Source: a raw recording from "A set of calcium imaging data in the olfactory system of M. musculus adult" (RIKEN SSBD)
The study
In vivo two-photon GCaMP imaging of sensory neuron cell bodies, their axon terminals in glomeruli, and mitral/tufted cells. The collection compares activity during nasal airflow (natural breathing, artificial sniffing or continuous flow) and during odors at several dilutions.

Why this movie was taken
It is one odor trial, acetophenone 1:100 (inferred from the label), in a living tracheotomized mouse with GCaMP3 in mitral/tufted cells (dendrites in glomeruli, inferred). Artificial sniffing has one cycle per 0.6 s (inferred). Exposure lasts 12 s; no stimulus trace exists, and onset near 55 s is inferred from other trials, so offset would be near 67 s. Both panels show the same 330 x 24 µm strip. Top: fluorescence. Bottom: dF/F against the mean of 48-53 s, blurred 4 µm: black no change, red +30%, yellow +80%, white +150% or more, blue -25%, cyan -50%. The 296 frames, each a mean of 3 scans, are 0.095 s apart and cover 48.0-75.9 s of an 81 s recording. Motion and bleaching are uncorrected; detector offset is not subtracted.

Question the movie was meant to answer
Does fluorescence in this strip change with odor exposure or with the sniff cycle, and if so where, when and in which direction?

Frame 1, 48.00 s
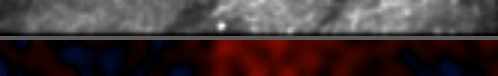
Mitral and tufted cells, the output neurons of the olfactory bulb, send apical dendrites into glomeruli. There they receive glutamate from sensory axons that generally share one odorant receptor, while local interneurons shape or suppress the drive. GCaMP3 in these cells brightens as calcium enters during depolarization and spiking, so it reports activity indirectly and with a lag. In other work, many olfactory sensory neurons also respond to the pressure of airflow, so sniffing alone can pace glomeruli without odor. This mouse's sniffs are imposed every 0.6 s, and acetophenone should arrive near 55 s, which tests whether odor adds to, suppresses or disrupts that rhythm.

The tissue is still in its pre-odor state, but it is not uniform. The strip crosses textured dendritic neuropil divided by two dark oblique gaps, probably glomerular borders or blood vessels. The middle territory, between the gaps, sits about 10% above its own 48-53 s mean, and the rise fades into the territory beyond the second gap, which is only about 2% up. The territory on the other side stays near baseline, with small patches slightly below. Sniff-driven calcium in one glomerulus would explain this, as would spontaneous activity, and tissue movement or slow bleaching could contribute. One frame cannot separate them; a rise and fall repeating every 0.6 s would favour sniffing.

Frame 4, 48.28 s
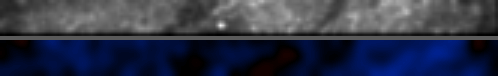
Calcium is falling across the mitral/tufted dendrites, and the territories do not fall together. The middle territory stays raised for about 0.1 s, ending sharply at the second gap, then fades to just below its mean by 48.28 s. The territory beyond that gap falls earlier: it is about 6% below its mean by 48.19 s, while the middle is still 5% above, and about 9% below by 48.28 s. The territory on the other side also slips slightly below.

A fall in under 0.3 s makes slow bleaching an unlikely cause. The bright spot and gaps stay nearly in place, so sideways movement explains little, although a shift in depth remains possible. The fall fits the declining half of a 0.6 s sniff cycle, with calcium being cleared and unbinding from GCaMP3 after a burst of input. The offset between neighbours suggests glomeruli with different sniff phases. Values below the mean need not signify inhibition, because the reference averages peaks with troughs. A renewed rise near 48.6 s would support the sniff explanation.

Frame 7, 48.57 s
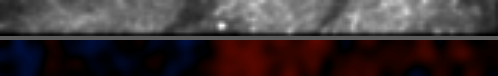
Mitral/tufted dendrites in two of the three territories are refilling with calcium, close to the predicted time. The trough lasts through about 48.38 s, the signal nears its mean at 48.47 s, and by 48.57 s the middle territory is roughly 8% above it. The territory beyond the second gap climbs from about -8% to slightly above its mean. The territory before the first gap only drifts back toward its mean.

The middle territory is raised again about 0.57 s after it was at 48.00 s, which supports sniff pacing, although one repeat cannot prove it. Airflow probably drives sensory axons to release glutamate, depolarizing these dendrites. Because the rise stops sharply near the first gap and structures hold their positions, uniform tissue movement is a less likely cause. The far territory completes most of its rise by 48.47 s, when the middle has made only about a third of its own. That hints that the far glomerulus runs slightly earlier in the sniff, on the way up as well as down, but the difference is a single frame.

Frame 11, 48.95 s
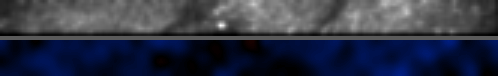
Mitral/tufted dendrites in the middle territory reach the top of a second calcium transient and then lose it, completing a cycle about as long as the imposed sniff. GCaMP3 there peaks near 48.66 s, about 11% above its mean, remains raised at 48.76 s, and is just below the mean by 48.95 s. The territory beyond the second gap is already at its much lower peak, about 3%, at 48.57 s; it is back around its mean by 48.76 s and about 6% below by 48.85 s, when the middle is still slightly raised.

The far territory therefore peaks and falls about one frame, 0.1 s, before the middle. A shift of the whole transient favours different sniff phases over a difference in duration alone. Earlier recruitment of its sensory axons, or inhibition that delays its neighbour, could set the order. The larger middle transient suggests stronger input on this sniff or weaker local inhibition. The territory before the first gap also dips slightly, so it may be weakly sniff-coupled, or a small depth shift may dim the whole strip. No odor is expected yet, so airflow is the likely driver.

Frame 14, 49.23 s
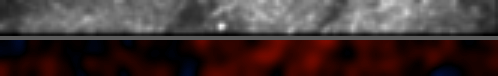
Mitral/tufted dendrites begin a third calcium transient about 0.6 s after the last, further evidence that airflow paces them before odor is due. The territory beyond the second gap moves first: its GCaMP3 signal climbs from about 7% below its mean to around it by 49.04 s, while the middle territory is still low. Both are above their means at 49.13 s, and by 49.23 s the middle one is the stronger, about 8% up against 4%.

Leading again, now from the very start of the rise, strengthens the case that the far territory runs earlier in the sniff cycle, perhaps because its sensory axons are recruited sooner or local inhibition delays its neighbour. The lead is only about one frame, so it needs repeating.

The territory before the first gap joins weakly, climbing from about -5% to 2% by 49.23 s. Weak sniff coupling, out-of-focus signal or a depth shift could explain that.

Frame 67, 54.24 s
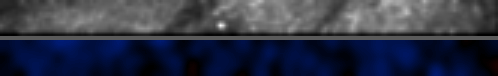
Mitral/tufted dendrites keep following the imposed sniffs throughout this odor-free stretch, and the current low signal is mainly the trough of that rhythm, not odor suppression. GCaMP3 in the middle and far territories swings about 5-7% either side of its mean every 0.6 s. The far territory leads the middle on nearly every cycle, by about 0.09 s on average, which makes different sniff phases likely, probably set by when sensory axons are recruited or by local inhibition. The territory before the first gap follows the same rhythm at about half the strength.

Sniff responses vary in size. At 51.5-51.7 s all three territories reach their largest pre-odor peaks, about 15% beyond the second gap, 11% before the first and 9% between, with the middle again a frame late. Structures stay in place, so a stronger shared airflow or spontaneous input is plausible, though a brief depth shift is not excluded.

From about 53.5 s the territory before the first gap stays roughly 3-7% below its mean, even while its neighbours rise. The others still reach their usual peaks and troughs, so bleaching of the whole strip is unlikely; weaker tonic drive, local inhibition or a local focus change could do it. Drifts of this size set the limit for calling any later decrease odor-evoked.

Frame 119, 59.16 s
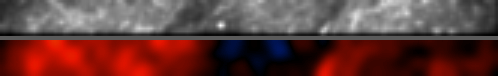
Acetophenone has reached the nose: mitral/tufted dendrites in the two outer territories abruptly gain calcium from about 55.8 s and build it over the next four or five sniffs. Beyond the second gap, GCaMP3 peaks rise from about 22% on the first odor sniff to 40% at 57.65 s; before the first gap, formerly the weakest territory, they reach 41% at 58.40 s. Both stay raised between sniffs at first, so each new input adds to calcium, or to slow GCaMP3 signal, not yet cleared. By 59.16 s the far territory drops to about 8% in its trough, while the first is still near 23%. Odor probably adds receptor-driven glutamate to the airflow-driven input.

The middle territory also brightens early, with sniff peaks to about 20% at 57.08 s, but its centre gains least and it is back at its mean by 59.16 s. The dark gap beside it rises by a similar absolute amount, so much of this may be out-of-focus light from responding neighbours, not odor drive of its own.

Sniff timing changes with odor. The first territory now peaks about 0.15 s after the far one, and the middle, which lagged before, peaks almost together with it. Odor therefore changes when, as well as how strongly, these dendrites fire in each sniff, perhaps through stronger sensory input or recruited inhibition.

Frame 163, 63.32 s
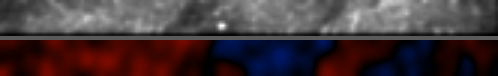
The odor-raised calcium has partly subsided in mitral/tufted dendrites, although acetophenone is probably still flowing (offset inferred near 67 s). Before the first gap, GCaMP3 falls steeply around 60-60.5 s, from about 20-30% above its mean to sniff peaks of only 9-17%, with troughs near 4-7%. Beyond the second gap, peaks shrink from about 22% to 13% and troughs return to the mean; dendrites bordering the gap stay higher. Adaptation of the sensory neurons is a likely cause: after a 30 s odor, habituated glomeruli still responded normally to electrical stimulation of the olfactory nerve (PMC4585128). Growing local inhibition could add to it.

Sniff coupling survives, and the territories keep their new order. The far peaks at 62.47 and 63.04 s each precede those of the first territory by about 0.1 s, and the middle peaks with the far instead of after it.

The middle territory has slipped slightly low, about 1-2% below its mean on average and a few percent more at its centre, with peaks near 5% and smaller sniff swings than before odor. An earlier peak with a smaller swing would fit inhibition cutting off the later part of each response, or reduced sensory input. The decrease is small enough that drift could produce it; light spilling from bright neighbours would hide rather than create it.

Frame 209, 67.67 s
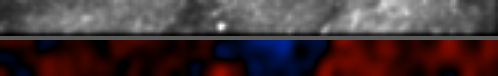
Odor still drives sniff-locked transients in mitral/tufted dendrites beyond the second gap, while the odor-raised calcium before the first gap fades further. The far dendrites peak at about 20% at 65.40 s, 12% at 66.63 s and 16% at 67.20 s, mostly above their usual pre-odor peaks of 4-11%, and fall to near their mean between sniffs. At 67.67 s they are rising again with undiminished strength. The response began about 11.9 s ago, so a 12 s exposure is probably only now ending.

In the first territory GCaMP3 averages only about 6% and touches its mean at 66.35-66.54 s before reaching 12% at 67.20 s. This decline happens while the far dendrites still respond, so adaptation or growing inhibition in this glomerulus fits better than odor removal; bleaching should have dimmed both. The far dendrites lead by 0.1-0.2 s on many sniffs, but both peak together at 67.20 s, so the lag varies.

The middle dendrites average about 3% below their mean, with peaks of 3-5% on the stronger sniffs at 64.17, 65.40 and 67.20 s. They still peak with the far territory, the timing they took up under odor. Mild suppression is plausible, but its size is close to the drift seen before odor.

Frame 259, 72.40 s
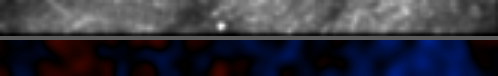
Acetophenone has stopped driving the far territory, and the three sets of mitral/tufted dendrites recover along different courses. Beyond the second gap, GCaMP3 makes its last odor-sized peak at 67.77 s, about 16%. The next reaches only 3%, and the small sniff transients that follow ride about 3% below the mean, so sensory input has fallen back to what airflow provides.

The first territory does the opposite. Calcium there rises again after the far collapse, peaking at 18% at 68.43 s and averaging about 9-10% until about 71.5 s, with clear sniff peaks, before easing to near its mean by 72.40 s. This may be an offset or rebound response; a few percent of odor responses in glomeruli and their surrounding neurons are of that kind in other work (PMC3578271). Lingering odor or a local focus change could also do it.

The middle dendrites sink to their lowest sustained level, about 4-7% below their mean per sniff, and stay there for some 3 s. They then recover within one sniff, peaking about 10% above the mean at 71.45 and 72.12 s. Their lag behind the far territory, about 0.08 s, returned earlier, soon after offset. A fall that outlasts the odor and then lifts is not bleaching, and no sideways jump accompanies it. Inhibition linked to the still-active first territory is possible, as is reduced glutamate input, which accompanies nearly all such suppression in other work (PMC8059884); depth drift is not excluded.

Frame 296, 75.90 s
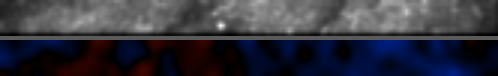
Mitral/tufted dendrites are again paced by airflow alone about 8 s after the odor response ended, and the pattern is close to that before odor. Beyond the second gap, GCaMP3 peaks at about 8% at 75.0 s and 7% at 75.62 s, one sniff apart, then falls to around -6% by 75.90 s.

The middle dendrites have kept their recovery. They peak 8-9% above their mean on most sniffs from 72.68 to 74.48 s, then about 5% at 75.05 and 75.71 s, within the range of their pre-odor responses. They again follow the far territory by about 0.07 s, so the near-synchrony seen under odor has gone. A depressed level that returns to a normal sniff rhythm fits a temporary loss of drive or gain of inhibition better than bleaching.

Before the first gap, calcium averages about 4% above its mean. It peaks at 11% at 75.14 s and outlasts the far signal, but the next sniff evokes only about half as much. Lingering odor or altered excitability could hold it up, though a local focus change could too.

Overall, odor adds to sniff-locked calcium in the outer territories and shifts sniff timing in this strip, while the middle dips modestly, most clearly after offset, for reasons this movie cannot settle.

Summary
Sensory axons release glutamate onto mitral/tufted dendrites in olfactory glomeruli, and GCaMP3 reports the resulting calcium with a lag. Before odor, airflow probably paced these dendrites: calcium rose and fell every 0.6 s, by about 6% either side of the mean in the middle and far territories and 3% in the first, with the middle trailing the far by about 0.08 s. From about 55.8 s both outer territories gained calcium over several sniffs, averaging 40% at the far peak (57.65 s) and 41% at the first territory's (58.40 s), and at first stayed raised between sniffs. By about 60.5 s the first had dropped to roughly 10%, and far peaks shrank with troughs near the mean, probably through adaptation of sensory neurons or growing inhibition. The middle brightened briefly, perhaps largely from out-of-focus light, then sat slightly low. Sniff timing also changed: the middle came to peak with the far territory and the first fell about 0.15 s behind. The far response collapsed near 68.0 s, about 12 s after onset. The first territory then rose again to 18% and stayed up until about 71.5 s, while the middle fell 4-7% below its mean and recovered abruptly near 71.4 s. Sniff transients of pre-odor size continued to 75.90 s. Detector offset is not subtracted, so true fractional changes are probably larger.

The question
Yes to both parts. Sniff-linked change is clear in all three territories, weakest in the first, before, during and after odor, although no airflow trace fixes its phase relative to inhalation. An odor-linked increase is clear beyond the second gap from about 55.8 to 68.0 s, matching the 12 s exposure, and before the first gap from about 55.8 s, strongest until 60 s. A decrease in the middle is small during odor (about 1-3%, similar to pre-odor drift) and clearest after offset, from 68 to 71.3 s. Three other acetophenone trials of the same strip show the same outer responses, the same post-offset dip in the middle and the same timing changes, so these are repeatable. No odor-free trial was compared, so odor-evoked inhibition is not proved.

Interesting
1. Odor shifts sniff phase differently in neighbouring territories. The middle's lag behind the far shrinks from about 0.08 s to 0.01 s and returns to 0.07-0.08 s afterwards; the first territory's grows from about 0.05 to 0.15 s, then shrinks. Stray light from the neighbours would have delayed the middle, not advanced it. Stronger excitation can advance mitral cells in a sniff (PMC7378796), but the middle's swing shrinks, so inhibition trimming late input is my guess. Confidence in the shift is fairly high, in its cause low. Faster imaging with an airflow trace, and sensory terminals imaged alongside, would test it.

2. The middle stays low for about 3 s after odor ends while the first territory remains active. Lateral inhibition, or weaker glutamate release from its own sensory axons, could explain this; in other work mitral/tufted suppression nearly always came with reduced glutamate (PMC8059884). Confidence in the dip is moderate to high, because it repeats across trials; depth drift is not fully excluded. Dual glutamate and calcium imaging with blank trials and a reference dye would separate these.

3. Far dendrites shift from raised calcium plus sniff pulses (56.3-59 s) to pulses with deeper troughs (after about 62 s). Adaptation or inhibition may remove sustained drive while sparing phasic input; slow GCaMP3 decay after large transients could contribute. Imaging sensory terminals with and without GABA-B block would test it.

